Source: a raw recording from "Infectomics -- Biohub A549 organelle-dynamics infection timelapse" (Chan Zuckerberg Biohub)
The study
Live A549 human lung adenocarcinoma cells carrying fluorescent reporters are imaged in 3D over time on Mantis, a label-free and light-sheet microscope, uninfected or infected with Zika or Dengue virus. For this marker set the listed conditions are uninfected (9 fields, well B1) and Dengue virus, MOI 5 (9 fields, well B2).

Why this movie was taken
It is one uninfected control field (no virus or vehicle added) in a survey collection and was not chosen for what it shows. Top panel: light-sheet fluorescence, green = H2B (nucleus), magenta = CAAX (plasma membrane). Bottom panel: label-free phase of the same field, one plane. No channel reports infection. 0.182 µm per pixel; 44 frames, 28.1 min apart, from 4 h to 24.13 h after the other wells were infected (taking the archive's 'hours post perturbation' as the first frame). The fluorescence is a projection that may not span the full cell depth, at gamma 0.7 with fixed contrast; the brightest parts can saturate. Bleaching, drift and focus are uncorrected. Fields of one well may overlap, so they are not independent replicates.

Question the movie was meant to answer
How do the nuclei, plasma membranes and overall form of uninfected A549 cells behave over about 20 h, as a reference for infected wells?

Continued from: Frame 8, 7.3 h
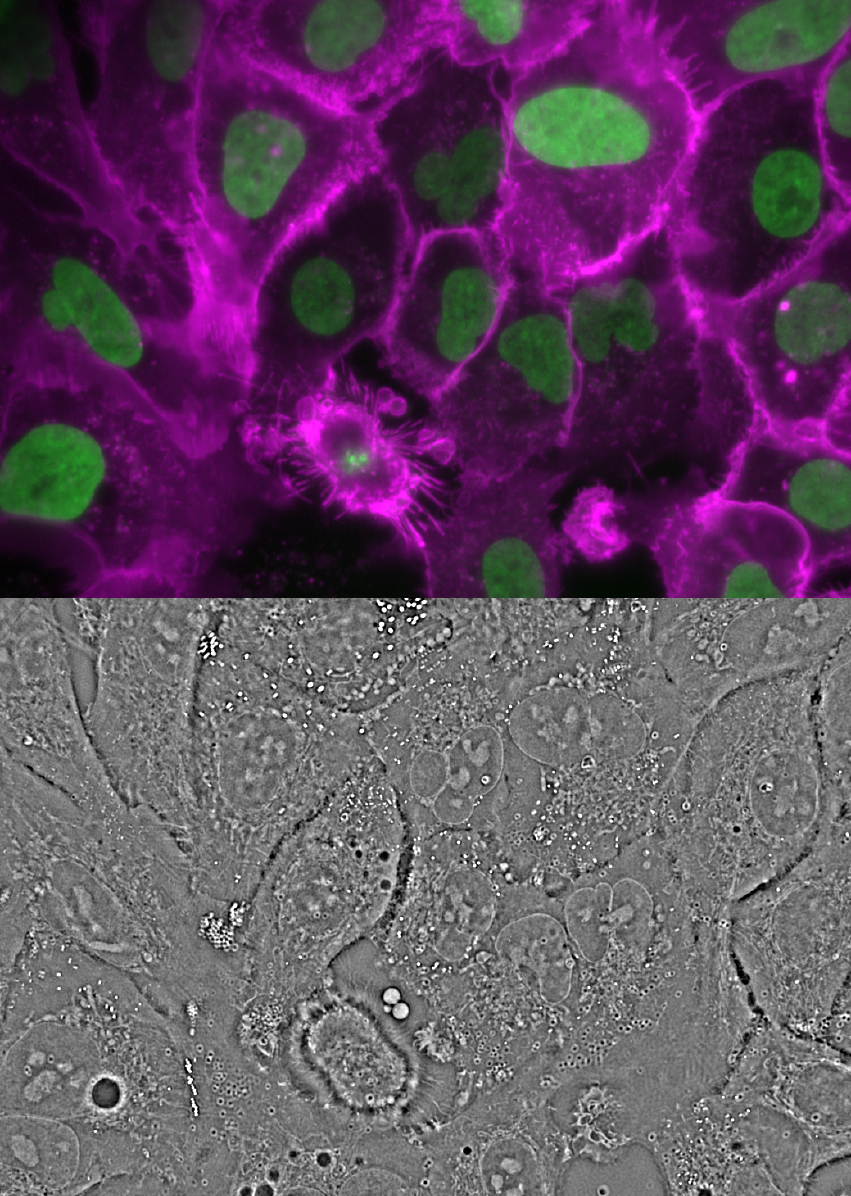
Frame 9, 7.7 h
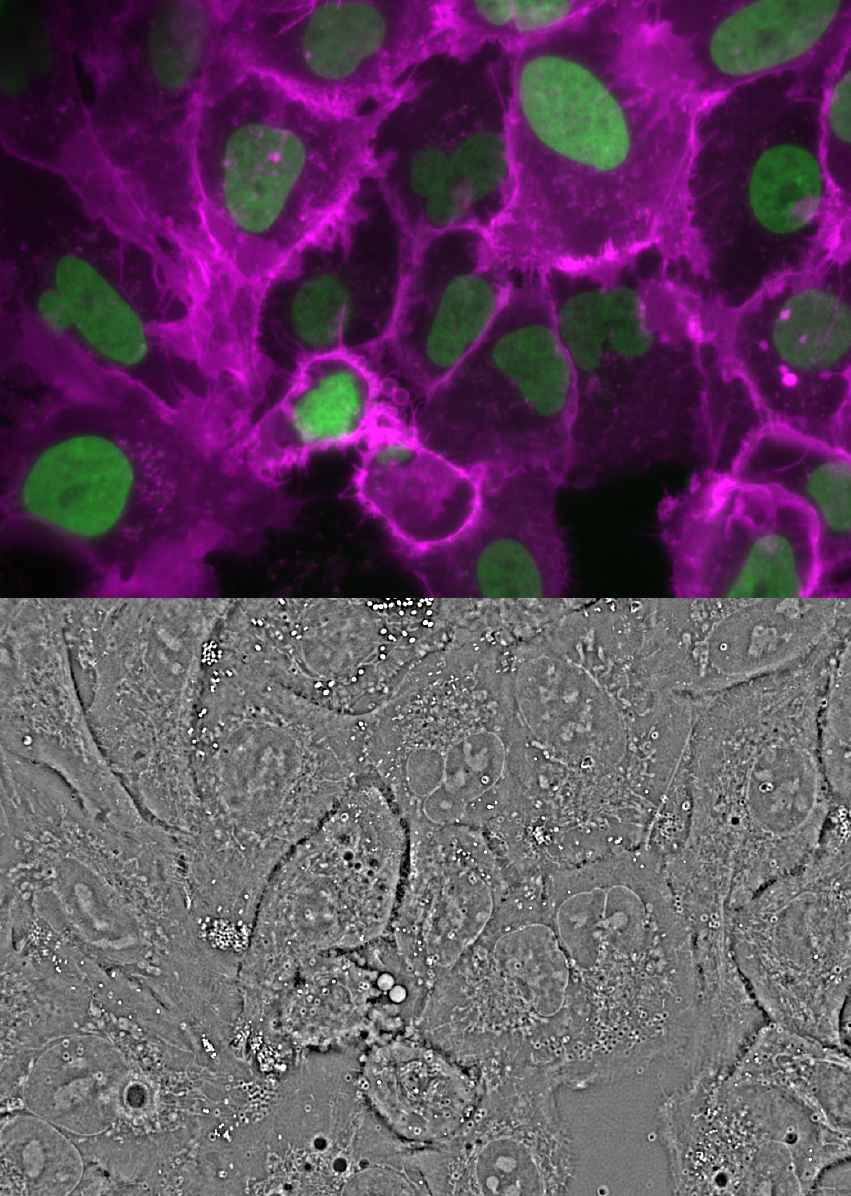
The mitotic cell has furrowed, so its blebbing was not death during mitosis. Two compact bodies, each with its own CAAX rim, now meet at a bright, blebbed neck, where the actomyosin ring has probably pinched the cell nearly in two; whether the cytoplasmic bridge has been cut cannot be seen. Prometaphase to a two-bodied stage took under an hour. Most of the radial retraction fibres are gone, and the upper body extends a tapered process, as if spreading back over the old footprint.

The upper body holds a compact, bright chromatin mass, fitting telophase or early nuclear re-formation. The other shows only a dim sliver near the neck. Its main chromatin may lie outside the imaged depth, but missegregation is possible; later frames should tell.

Below the former compact pair, bare substrate has widened again and the CAAX-rich body is gone. The adjacent cell now carries heavy ruffles, so that body was probably its ruffle, since folded back. The bright-CAAX cell's nucleus has turned obliquely without condensing.

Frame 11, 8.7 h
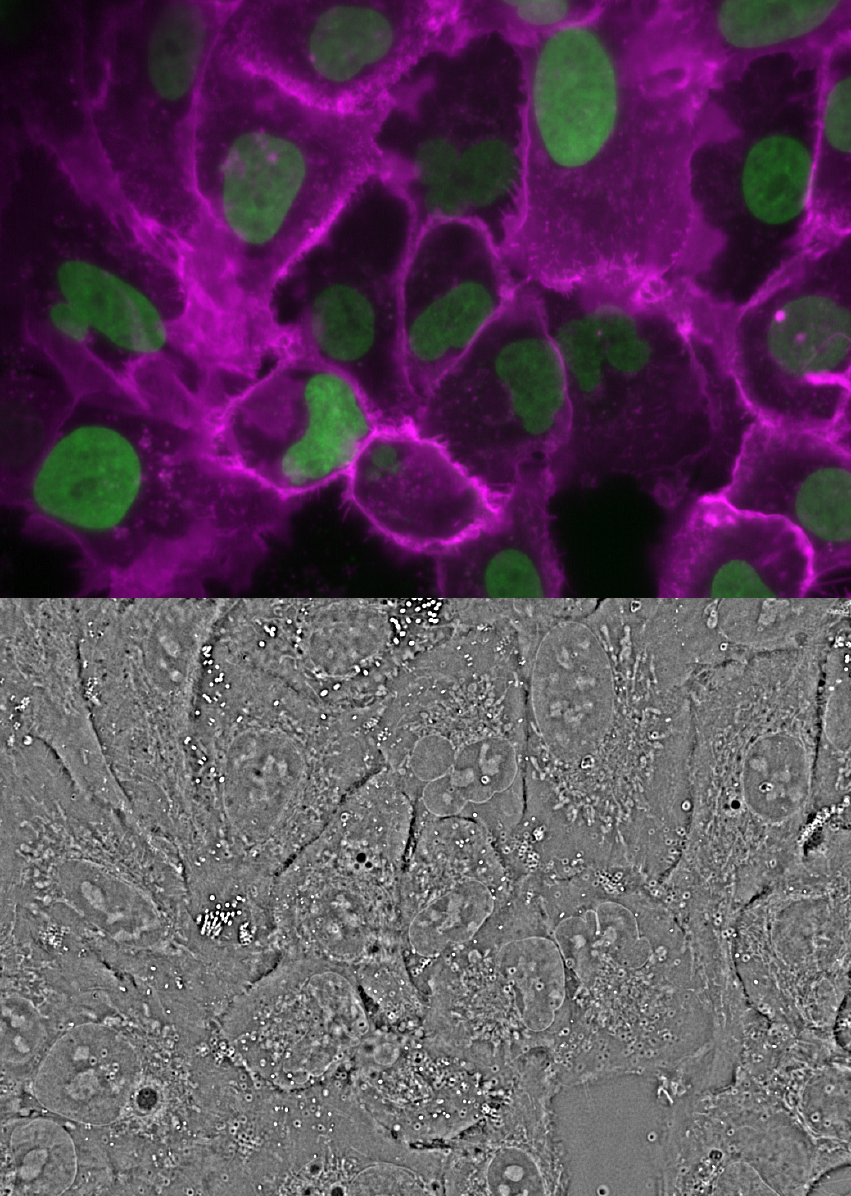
The furrowed cell is leaving mitosis with what looks like a grossly unequal share of chromatin between its two halves. The upper half's compact mass has opened from about 130 to 200 µm² into a large, bean-shaped nucleus, mostly within the first half hour, fitting decondensation and import-driven swelling. A broad, diffuse CAAX patch covers the cytoplasm beside its concave face. It resembles the neighbouring membrane sheets, so it is more likely an overlapping lamella than Golgi or endosomes.

The lower half has broadened but still shows only a small, dim H2B body near the neck, about 4% of the pair's summed H2B, and phase shows granules without a clear full-sized nucleus. Chromatin hidden outside the imaged depth is therefore less likely than at 7.7 h. Nearly all of it probably went to one side, leaving the other with a micronucleus-like body. Such errors are known in aneuploid cancer lines, and no virus was added here.

The blebbed neck has become a smoother contact as both halves respread, the lower one pushing out a spiky corner; abscission remains unresolved. Nearby, the heavily ruffled cell has drawn its folds into a cleaner rim.

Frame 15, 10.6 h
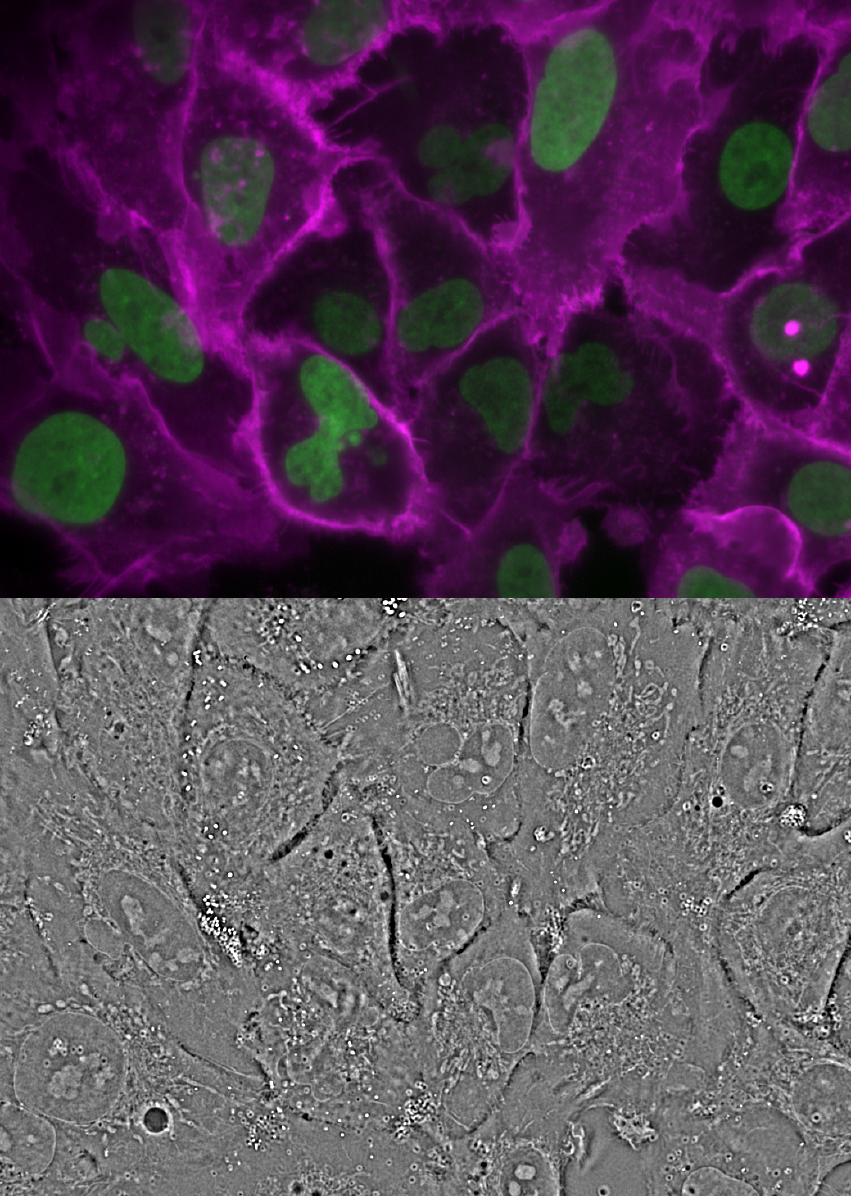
Cytokinesis has failed: the two halves of the furrowed cell have rejoined as one. Between 8.7 and 9.1 h the CAAX membrane between them disappeared and their outer rims became one continuous outline, so the cleavage furrow probably regressed before abscission. Fusion of already separated daughters is possible but less likely, given how quickly the partition was lost at their original neck. In other cells, DNA left in the cleavage furrow can end in incomplete abscission and a binucleate cell when the Aurora B checkpoint fails [PMC5192180]; the lopsided chromatin here might share part of that cause, though no bridge is resolved.

The single cell now holds nearly all its chromatin in a nucleus that has reshaped from a bean into a dumbbell, with small bodies beside its waist, probably micronuclei or buds. Its summed H2B has fallen by about 40% since just before mitosis, within the 8–53% fall of three neighbours that did not divide, so little chromatin appears to have been lost. It has therefore probably kept the replicated genome, which could help produce lobed nuclei like its neighbours'. The CAAX patch beside the concave face drew into a sharp-edged sheet by 9.6 h and was gone by 10.1 h, as an overlapping lamella would.

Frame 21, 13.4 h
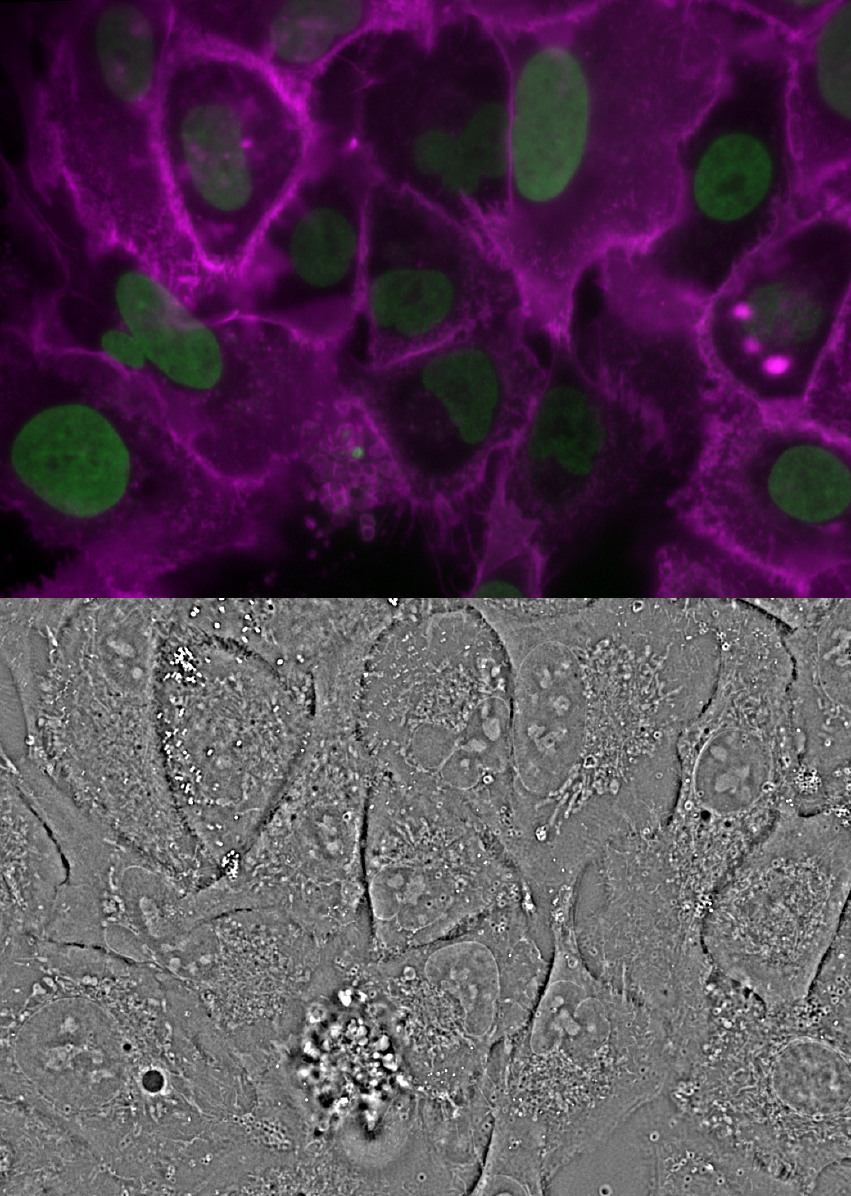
The cell that failed cytokinesis has died, about 5 h after its aborted division. Until 12.0 h it stayed spread, with a deeply lobed nucleus and a separate small chromatin body, which supports a micronucleus. Within the next half hour it collapsed into a blebbing sphere trailing retraction fibres, its chromatin shrunken and clumped. By 12.9 h it was a cluster of CAAX-bounded vesicles with only scraps of H2B in the imaged depth; some of the remains may have lifted out of it. This sequence fits apoptosis: caspases probably drove actomyosin contraction, detachment and chromatin breakdown, though no marker tests this. Mitotic re-entry is ruled out by the fragmentation. The failed division is a plausible cause; light damage is another. With no virus added, such death belongs to the baseline.

The neighbour with the lobed nucleus quickly spread a lamella into the vacated area, partly resealing the sheet, and the corpse shifted away from it. Phase shows organelles of CAAX-dim cells beside the corpse, so its surroundings are not simply open substrate.

In a cell across the sheet, intense CAAX bodies rose from two to about five by 12.4 h, then fell to three, the largest about 11 µm². They could be endosomes or lysosomes fusing, or bodies moving in and out of the imaged depth.

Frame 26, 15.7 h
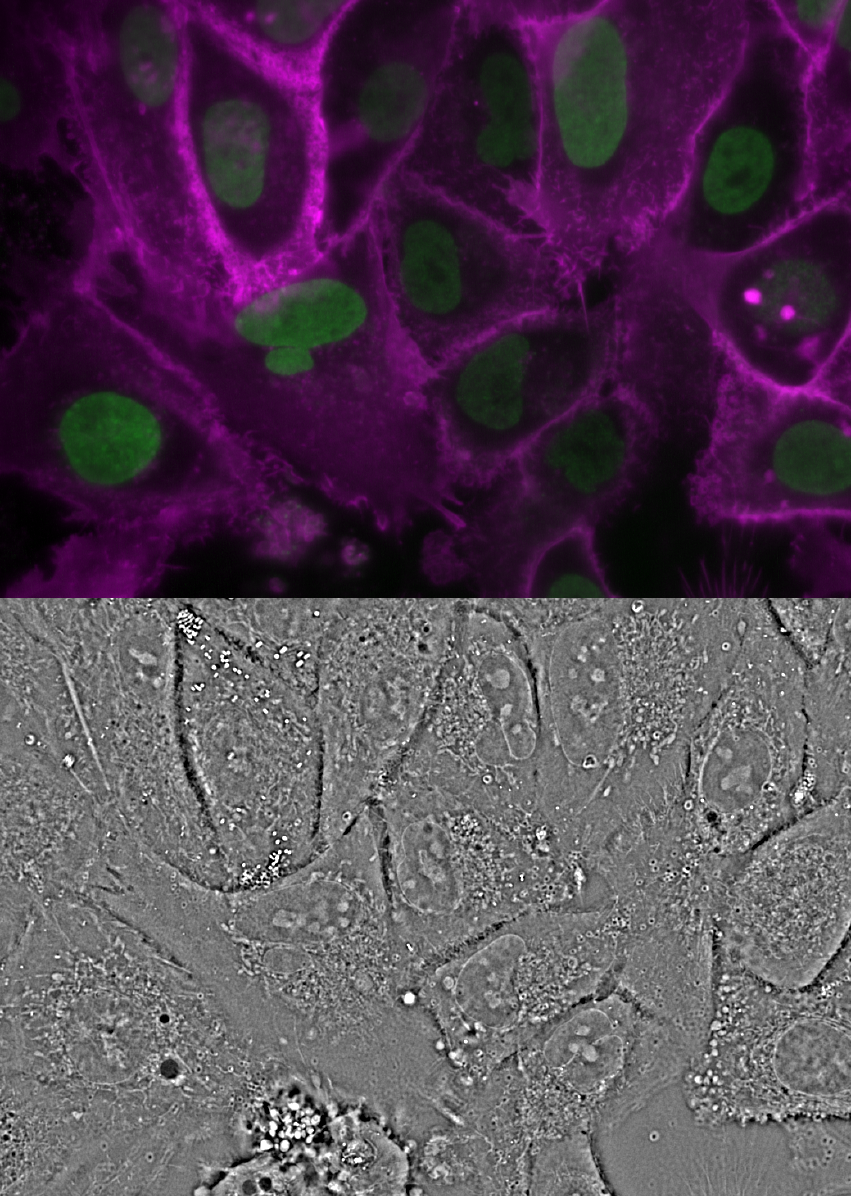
The cell with the lobed nucleus, which spread towards the corpse earlier, is now moving into the breach with its whole body. Its broad lamella covers the dead cell's old site and ends in short spikes. Its nucleus followed about 25 µm sideways and turned crosswise, its small lobe still attached, so the lobe probably survives movement and rotation as a stable nuclear shape.

Room also opened on its other flank: by 14.3 h a small neighbour with a smooth nucleus had moved away between the cells above, and the lobed-nucleus cell filled the vacated ground. The sheet is thus resealing by migration and neighbour exchange.

The corpse has shed vesicles. Its H2B scraps were almost undetectable at 14.3–14.8 h and returned as specks at 15.2 h, so depth, not only degradation, governs what is seen. Next to it a CAAX-dim living cell contracted onto radial retraction fibres by 15.2 h and is now thick-edged and blebbed as it opens out again: probably mitotic rounding, cut off by the field's edge, or a transient contraction. A fragment carrying both H2B and CAAX lies within its outline and may have been engulfed, though it could lie above the cell. Across the gap, a marginal cell has withdrawn onto fine retraction fibres and may also be starting to round.

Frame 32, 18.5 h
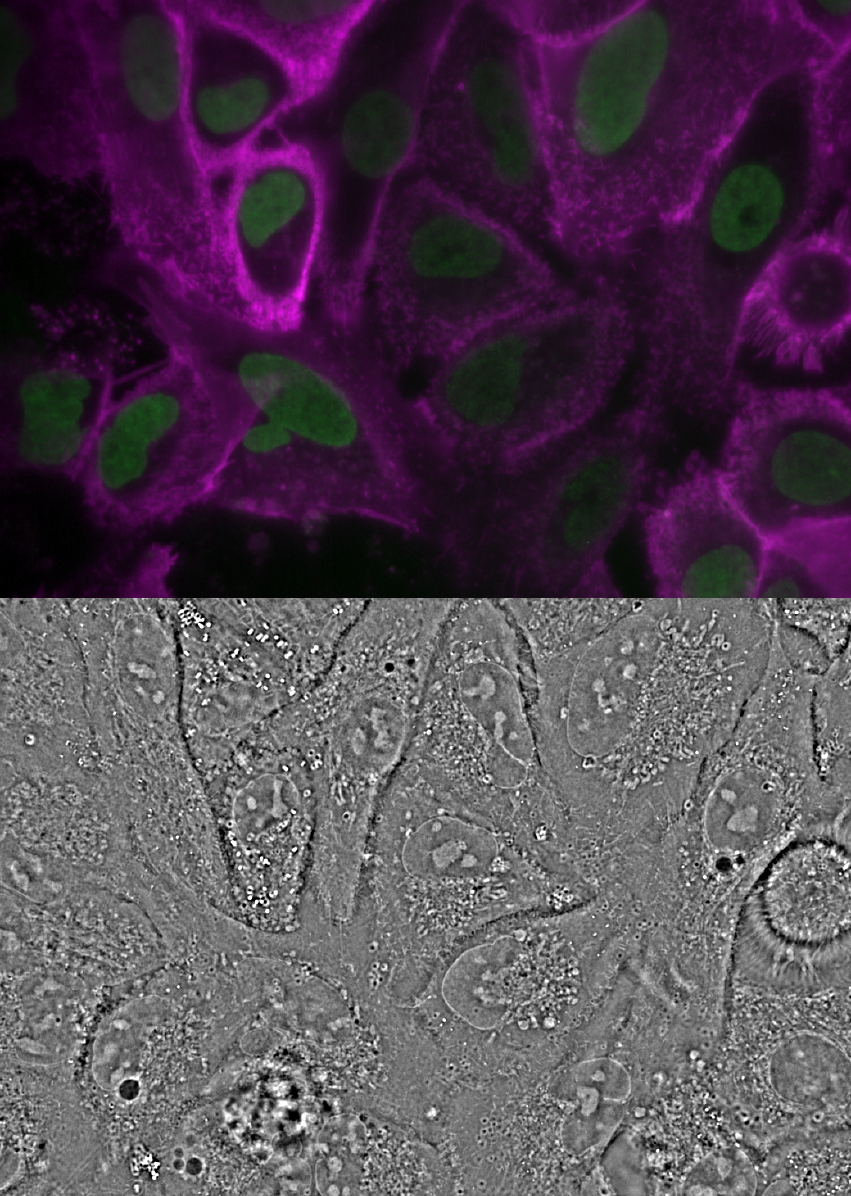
Two uninfected cells have divided almost in step, and their furrows have held so far. The round-nucleus cell beside the lobed-nucleus cell showed coarser chromatin at 16.2 h, suggesting prophase. By 16.6 h it and the strongly CAAX-outlined cell above were rounded on radial retraction fibres with condensed chromosomes; by 17.1 h each had become two bodies with separate chromatin. Both pairs then respread quickly, probably as cortical tension fell and adhesions re-formed.

Unlike the failed division, each daughter received a substantial nucleus, and CAAX membrane still separates the sisters, though abscission is unresolved. The lower pair re-formed lobed nuclei from a round parental nucleus, so lobing can arise at mitotic exit without failed cytokinesis.

A third division is probable: the marginal cell across the gap rounded by 16.2 h, blebbed at 16.6 h and came back with a spread body and nucleus by 17.6 h, but the field's edge hides any sister. The CAAX-dim cell beside the corpse has also respread, with a nucleus in phase, so its rounding was not death.

The cell with intense CAAX bodies has since rounded up too, after its chromatin broke into condensed clumps at 18.0 h. It is entering mitosis; its bodies may have dispersed or left the imaged depth. The lobed nucleus rotated with its small lobe still attached.

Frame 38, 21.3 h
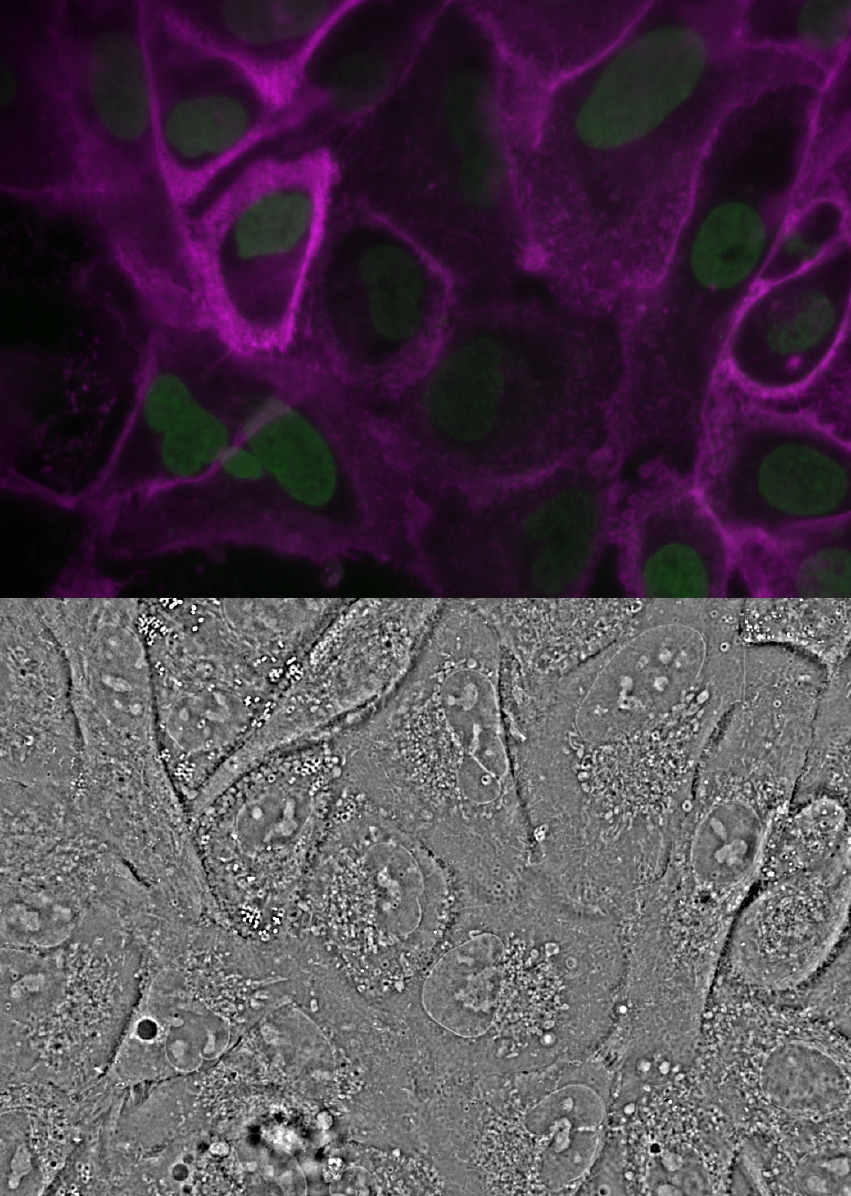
The cell with the intense CAAX bodies was in mitosis: by 19.0 h it had become two CAAX-rimmed daughters. Dim H2B is visible in both now, clearest as a nucleus in the lower, apparently larger daughter, where a bright CAAX body appeared by 19.5 h and another by 19.9 h; they may be inherited endosomes or lysosomes. Both daughters remain compact two hours later, slower to respread than the earlier pairs, perhaps confined by neighbours.

The upper pair's sisters are being parted. The elongated cell beside them withdrew its lower process, moved its nucleus away and wedged a tapered arm between them, making completed abscission likely. The cell to its right turned and moved into the vacated ground.

In the lower pair, one sister moved out of view. The other's nucleus became smooth and elongated by 19.9 h, then deeply indented as it moved up against the lobed-nucleus cell. Its lobing is therefore at least partly dynamic, probably shaped by cytoskeletal forces or crowding, rather than simply fixed at mitotic exit.

